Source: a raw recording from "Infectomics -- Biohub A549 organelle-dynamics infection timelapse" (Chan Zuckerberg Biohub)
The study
Live A549 human lung adenocarcinoma cells carrying fluorescent reporters are filmed by light-sheet and label-free microscopy, uninfected or after dengue virus (MOI 5), to build a collection on organelle dynamics during infection.

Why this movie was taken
It is one of six fields of the uninfected control, all in well C2; 30 fields are labelled dengue. Fields of one well may overlap. The archive records no virus or vehicle for this control, but row C wells may have had an unrecorded treatment. Left: fluorescence, green = SEC61B (endoplasmic reticulum), magenta = pAL40 (viral infection reporter). From general knowledge, not the record, such flavivirus sensors are anchored in the endoplasmic reticulum and move into the nucleus when cut by the viral protease. Right: label-free phase, one plane, not recorded (black) in frames 21, 23-24, 47, 50, 60, 62-64 and 67. 67 frames, 30 min apart, 3 to 36 h after the other wells were infected; 0.227 µm per pixel. Fluorescence is a projection that may not span the whole cell depth, at gamma 0.7 and fixed contrast; the brightest parts can saturate. Bleaching, drift and focus are uncorrected.

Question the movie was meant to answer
Without added virus, do cell shape, number, the endoplasmic reticulum and the reporter's brightness and location change over time, and if so how?

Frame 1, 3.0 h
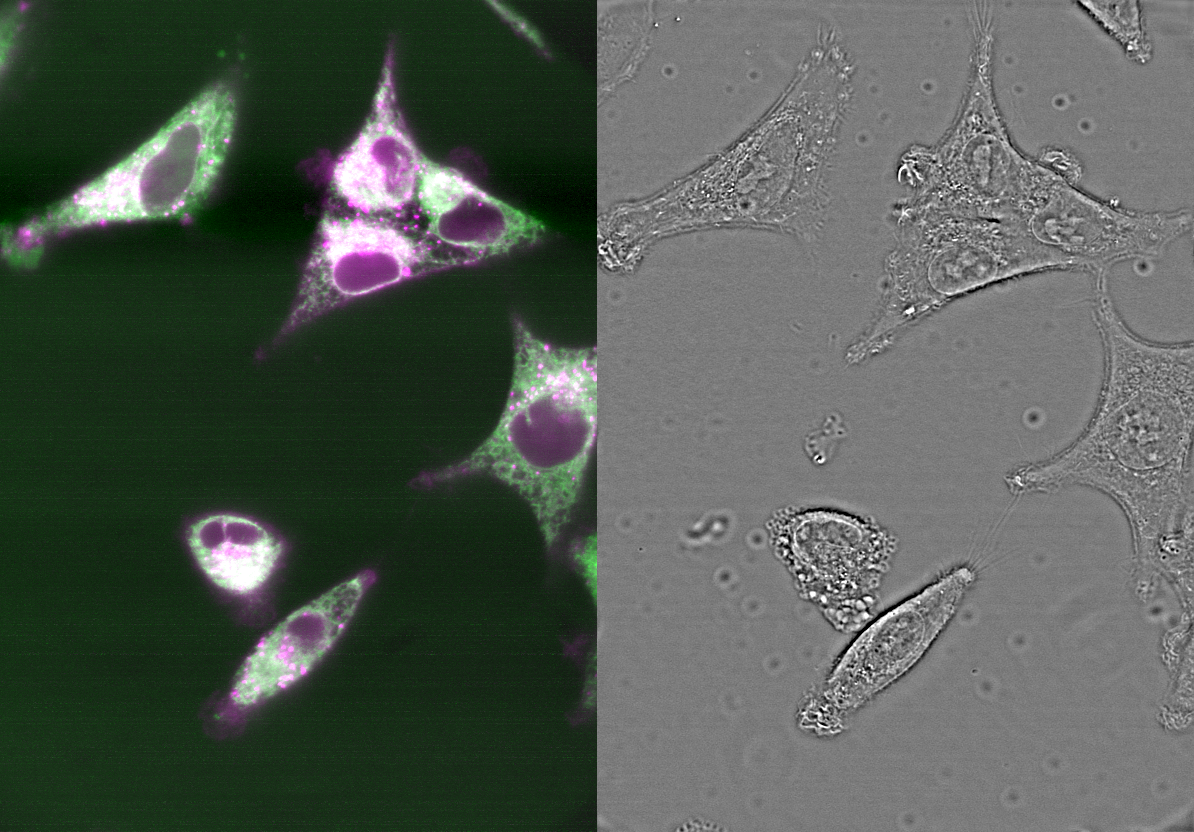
These are A549 cells, an epithelial line from a human lung tumour, growing sparsely enough to spread, crawl and divide. Their endoplasmic reticulum (ER) is one continuous membrane: SEC61B, a subunit of the channel that passes new proteins into it, marks the nuclear envelope, dense membrane beside the nucleus and a looser peripheral network, best resolved in the broad cell at the right edge. Dengue remodels this membrane to replicate, and sensors like pAL40 are generally held there until viral protease frees them to enter the nucleus. This control asks what both do without added virus.

At 3 h most cells are attached and polarised, with tapered ends and fine fibres, probably retraction fibres, and three cells form a touching cluster. pAL40 overlaps SEC61B around the nucleus, but also sits in puncta, in surface protrusions with little SEC61B, and at moderate level inside most nuclei. Nuclear signal therefore exists at baseline, perhaps from uncut or degraded reporter or out-of-focus light, so only a rise over time would be informative. Expression varies between cells. Nuclear envelope folds enter some nuclei, and one small, compact cell has a nucleus partitioned by SEC61B-bearing membrane and a vesicle-rich margin; it may be stressed or poorly spread, which later frames can test.

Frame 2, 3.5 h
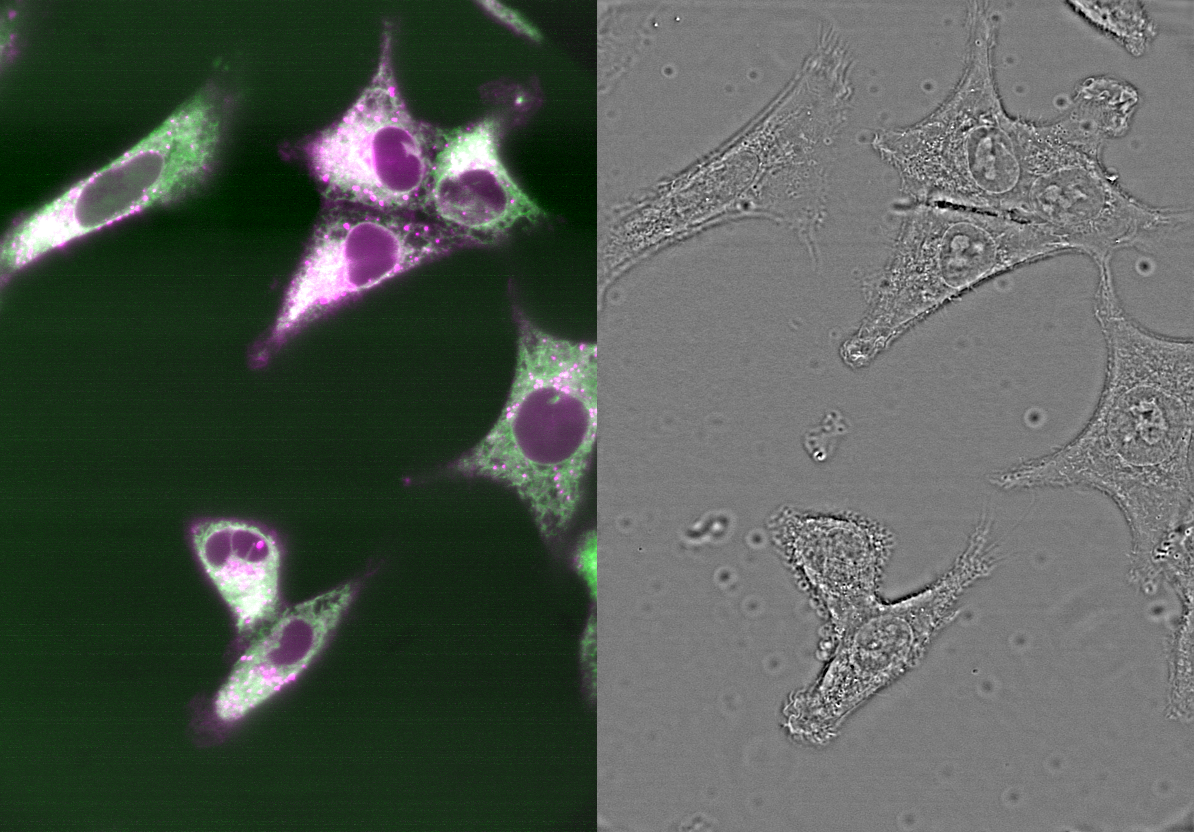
Without added virus, these cells are crawling and reshaping, and the ER is carried along and redistributed as they do so. In the lower cell of the cluster, dense ER that lay between the nucleus and its neighbour now fills the tapering arm, while the nucleus has turned and rounded. Motors and cytoskeletal flow probably drive this repositioning. The upper cell's curled ruffle has given way to a flatter, pointed extension that ER now approaches, while its right-hand neighbour has enlarged a ruffled protrusion carrying pAL40 but little SEC61B. In the isolated cell at upper left, the nucleus has shifted toward the previously ruffling end, leaving fibres probably trailing at the opposite end.

The compact cell has elongated to touch the spindle cell and its vesicle-rich margin has diminished, favouring incomplete spreading over damage. Its nucleus remains partitioned, and one compartment now contains a bright pAL40 body beside a thin SEC61B-bearing thread, probably reporter gathered at an infolding of the nuclear envelope. Such focal signal within a nuclear outline therefore arises without added virus. Elsewhere, envelope folds shift between cells and pAL40 puncta persist, with no convincing rise in diffuse nuclear signal.

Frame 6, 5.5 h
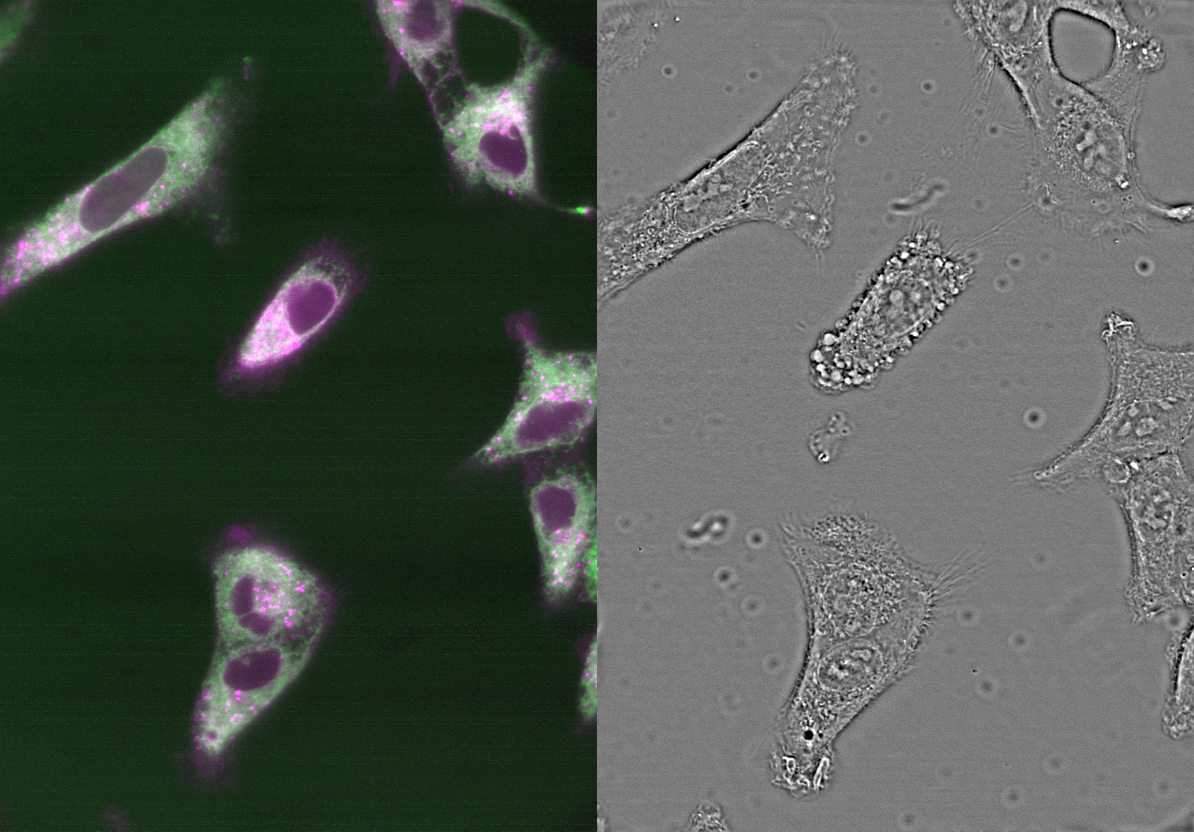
The broad cell at the right edge has divided, which shows that this uninfected population is cycling. Between 3.5 and 4.0 h it rounded up on retraction fibres and lost its single nuclear outline. ER and pAL40 puncta surrounded two dark, ER-poor areas, probably separating chromosome masses. Two cells were present at 4.5 h, and by 5.0 h both were respreading with clear nuclei. pAL40 fills those daughter nuclei again but was weak in the dark areas, suggesting that some of the baseline nuclear signal is a soluble pool that disperses at mitosis and is re-imported, without viral protease.

The three-cell cluster has come apart. The lower cell pulled away, drawing out thin tethers rich in pAL40 but poor in SEC61B that were gone by 5.5 h. It is now narrow and edged with blebs or vesicles, perhaps from cortical contraction on detachment, though stress is possible. The formerly compact cell has spread against the spindle cell, supporting incomplete spreading, but its nucleus remains lobed. Its intranuclear pAL40 body sits on a short SEC61B-bearing stalk until 5.0 h and is no longer seen at 5.5 h, fitting a transient envelope fold or a turn of the nucleus.

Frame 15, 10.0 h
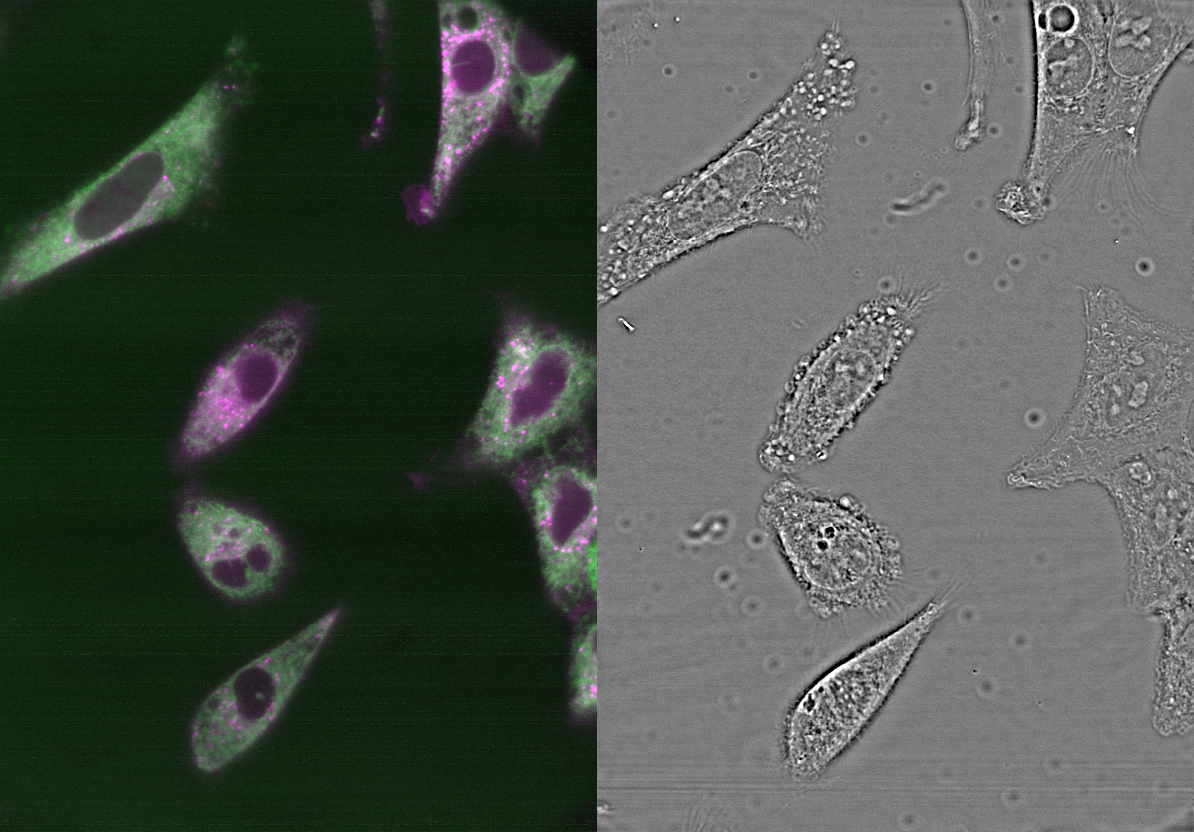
The cells are renewing contacts and polarity rather than multiplying: no new division is visible. The spindle cell and the cell with the partitioned nucleus separate between 6 and 8 h. By 9 h the spindle cell has extended a long process tipped with pAL40 but little SEC61B, and loose ER occupies its base. By 10 h ER reaches farther along it, probably following microtubules into a protrusion first built by actin.

Its former partner is compact again, so incomplete spreading after plating no longer explains its shape well. Its nucleus stays divided, suggesting stable lobulation or multinucleation, and by 10 h small ER-free spaces, probably vacuoles, have appeared beside it. The blebbing cell smooths by about 8 h, arguing against irreversible injury, though some vesicles return.

The two daughters keep contact as their nuclei enlarge, consistent with early interphase. Nuclear pAL40 does not rise. Total pAL40 falls in several cells, perhaps through bleaching, turnover or thinning.

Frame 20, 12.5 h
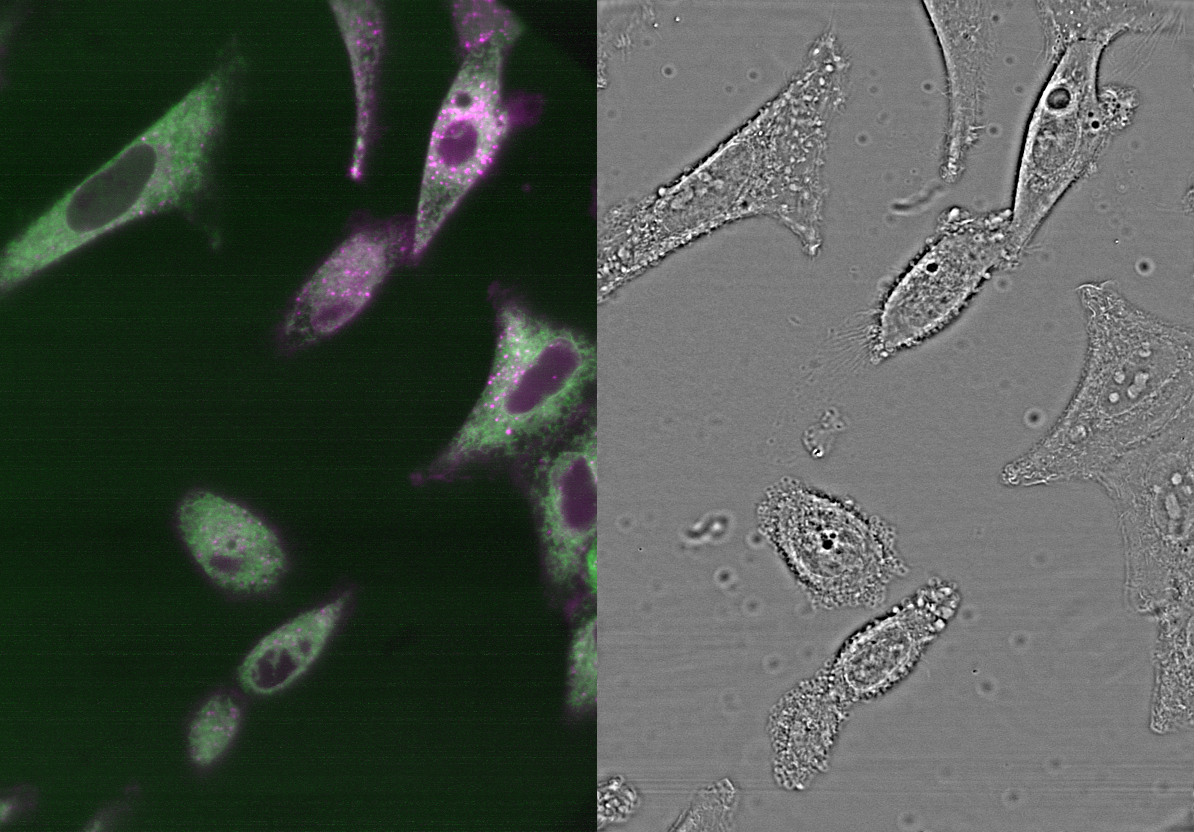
A second division confirms that this uninfected population is cycling: the spindle cell rounds up by 10.5 h, and by 11.0 h two heavily blebbing daughters have formed. They smooth and begin respreading by 11.5 h, so the blebbing was probably transient cortical contractility around cytokinesis rather than death. The upper daughter's nucleus is indented by SEC61B-bearing membrane and stays low in pAL40, as its mother's was; the lower nucleus is poorly resolved.

The previously blebbing cell migrates toward its upper-right neighbour, led by a ruffle carrying pAL40 but little SEC61B, consistent with actin-driven advance ahead of the ER. It trails retraction fibres, apparently sheds a membrane remnant, and meets that neighbour's advancing tip by about 12 h. Its nucleus, hidden in dense ER from 11.0 h, reappears near the rear at 12.5 h, suggesting front–rear polarisation.

The compact cell's nuclear lobes become obscured, but overlying ER or changed height could explain this without fusion. Nuclear pAL40 does not rise convincingly in any cell.

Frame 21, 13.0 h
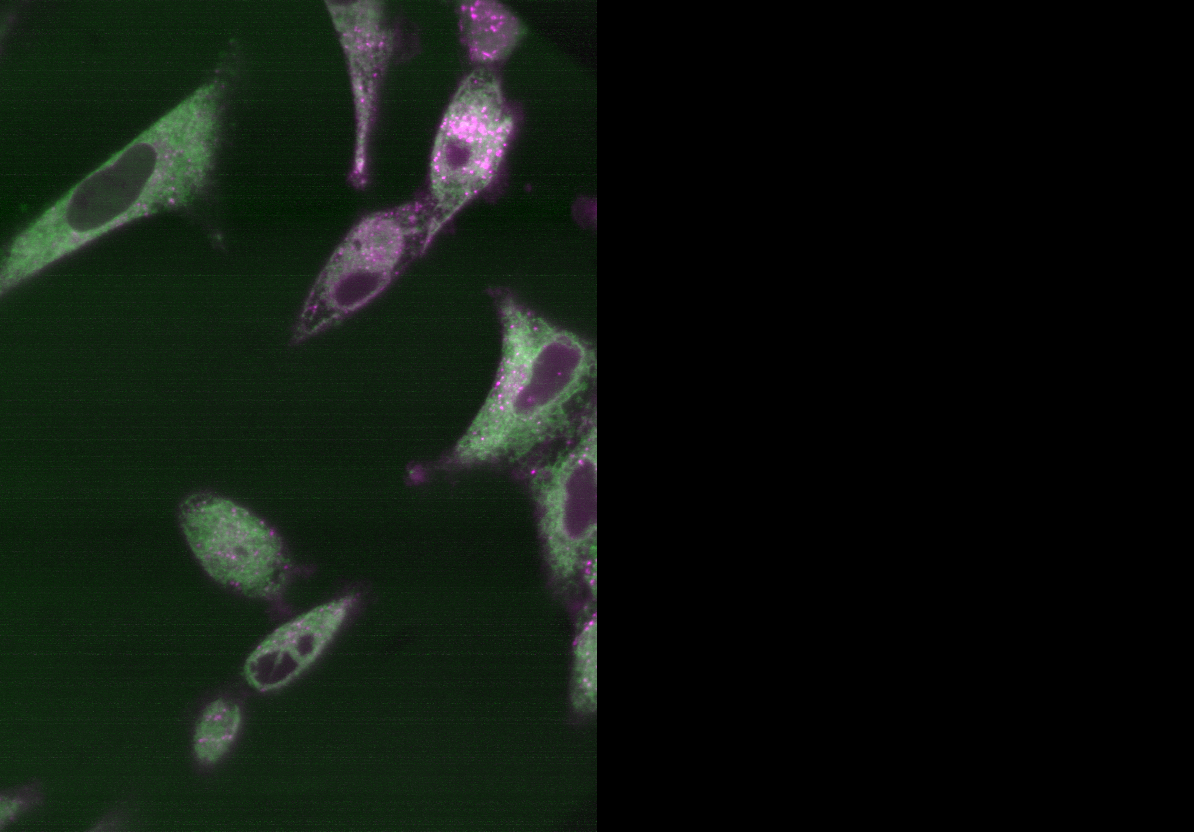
The migrating cell is consolidating its front–rear polarity. Its nucleus is now sharply outlined by SEC61B at the rear, behind a compact mass of ER and pAL40 puncta, and the cell behind it narrows into a tail lined with ER strands. Loose ER and puncta have also entered the front, where at 12.5 h there was mostly pAL40-bearing ruffle. This fits ER following an actin-built protrusion, probably along microtubules.

The upper-right neighbour has shortened and broadened, and a gap now separates its body from the cell above, although its thin tip still meets the migrating cell. Its puncta crowd over a smaller visible nuclear area, suggesting contraction or thickening; mitotic rounding is possible but unproven.

SEC61B-bearing membrane now divides the upper daughter's nucleus into clear compartments, so the indentation has persisted as it respreads. The compact cell's nucleus is almost entirely obscured, probably by overlying ER. Nuclear pAL40 still does not rise.

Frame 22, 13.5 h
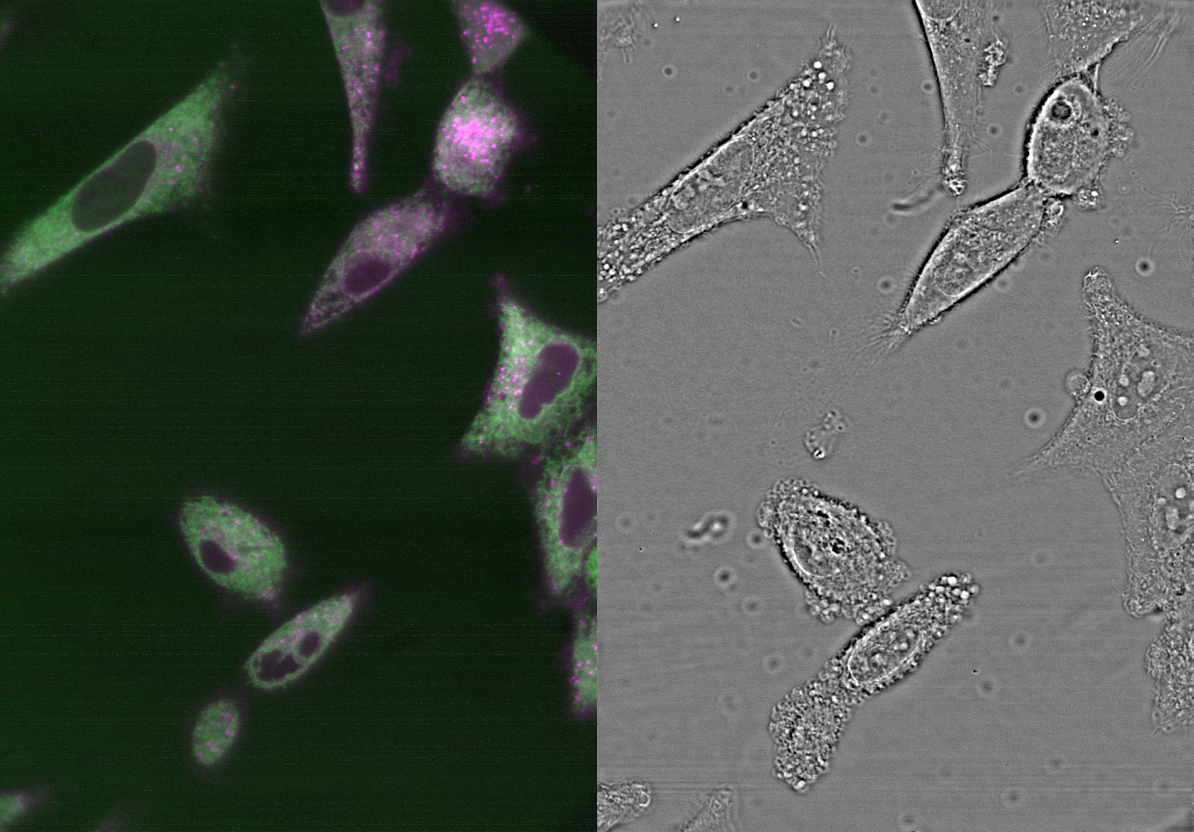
The upper-right neighbour has continued to contract: it withdraws its pointed tip toward its body, shortens and rounds, while pAL40 puncta gather centrally and its nuclear outline disappears. Actomyosin shortening and inward organelle transport could explain this. Phase still shows a ruffled margin and contact with the migrating cell, and there is no ER-poor chromosome area like that in the first division, so mitotic entry remains unproven.

The migrating cell keeps its nucleus at the rear, with an ER network filling its tail and phase-visible retraction fibres behind. A broad cell at right pulls back its lower-left process, whose pAL40-rich tip is lost from fluorescence, leaving fine fibres in phase.

An ER-free compartment with moderate pAL40 reappears in the compact cell, supporting temporary obscuring of its nucleus rather than loss. The recent daughters still touch through granular margins with little SEC61B; the upper nucleus remains divided. Nuclear pAL40 does not clearly rise.

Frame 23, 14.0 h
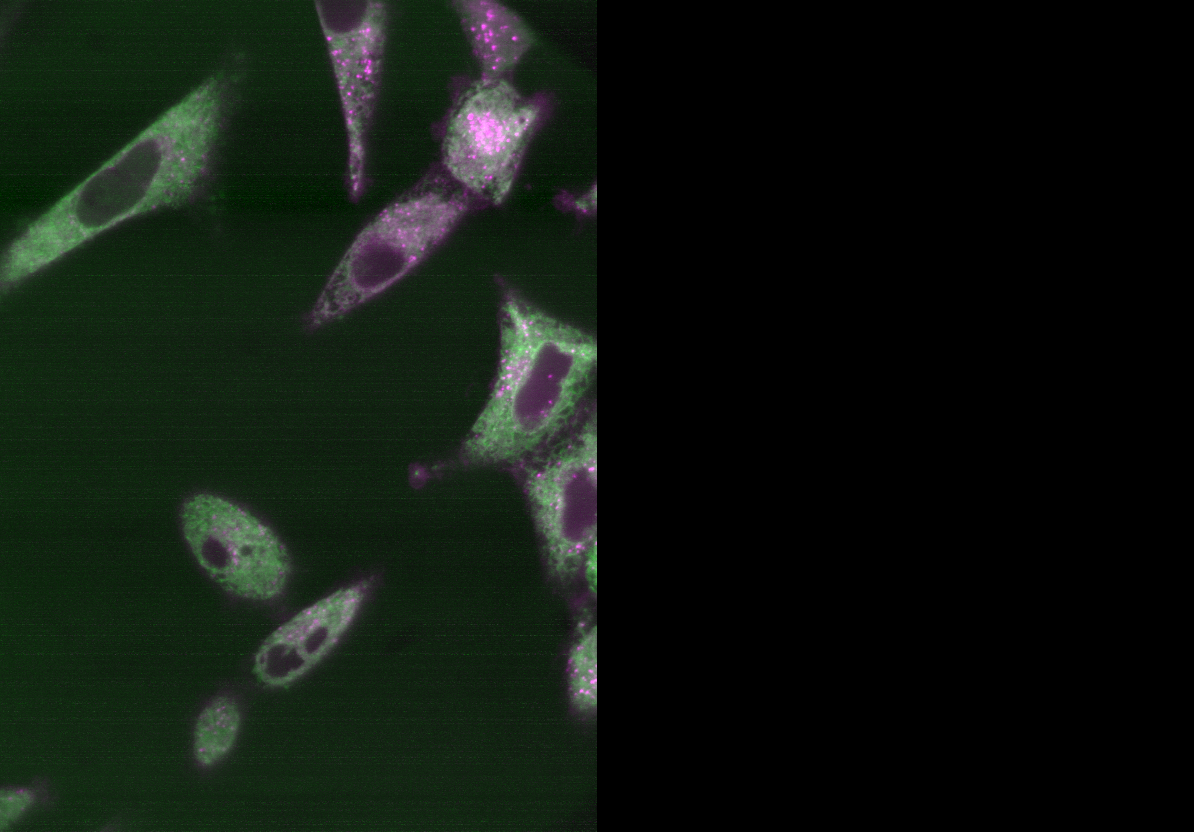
The upper-right neighbour is spreading again, so the contraction seen at 13.5 h was reversible and mitotic rounding now looks unlikely. It has become angular, with SEC61B-bearing ER reaching into pointed corners and pAL40-rich, SEC61B-poor protrusions beyond them. Its puncta remain central but are less tightly packed, probably as the cell flattens; its nucleus is still hidden.

The migrating cell keeps its polarity, and fine ER strands now reach farther forward toward that neighbour; without phase this interval, contact cannot be confirmed.

The broad cell at right now has a long, thin process at the corner it had withdrawn, ending in a pAL40-rich bulb with a trace of SEC61B. It may be new outgrowth, or membrane refilling a retraction fibre. One of the puncta within its nuclear outline has been there since about 9.5 h and now stands out about twice as strongly, so it probably belongs to the nucleus or its envelope rather than to overlying cytoplasm.

The compact cell shows a second small ER-free space, either a vacuole or another nuclear lobe. The upper daughter's nucleus stays divided, and no nucleus shows a clear rise in diffuse pAL40.

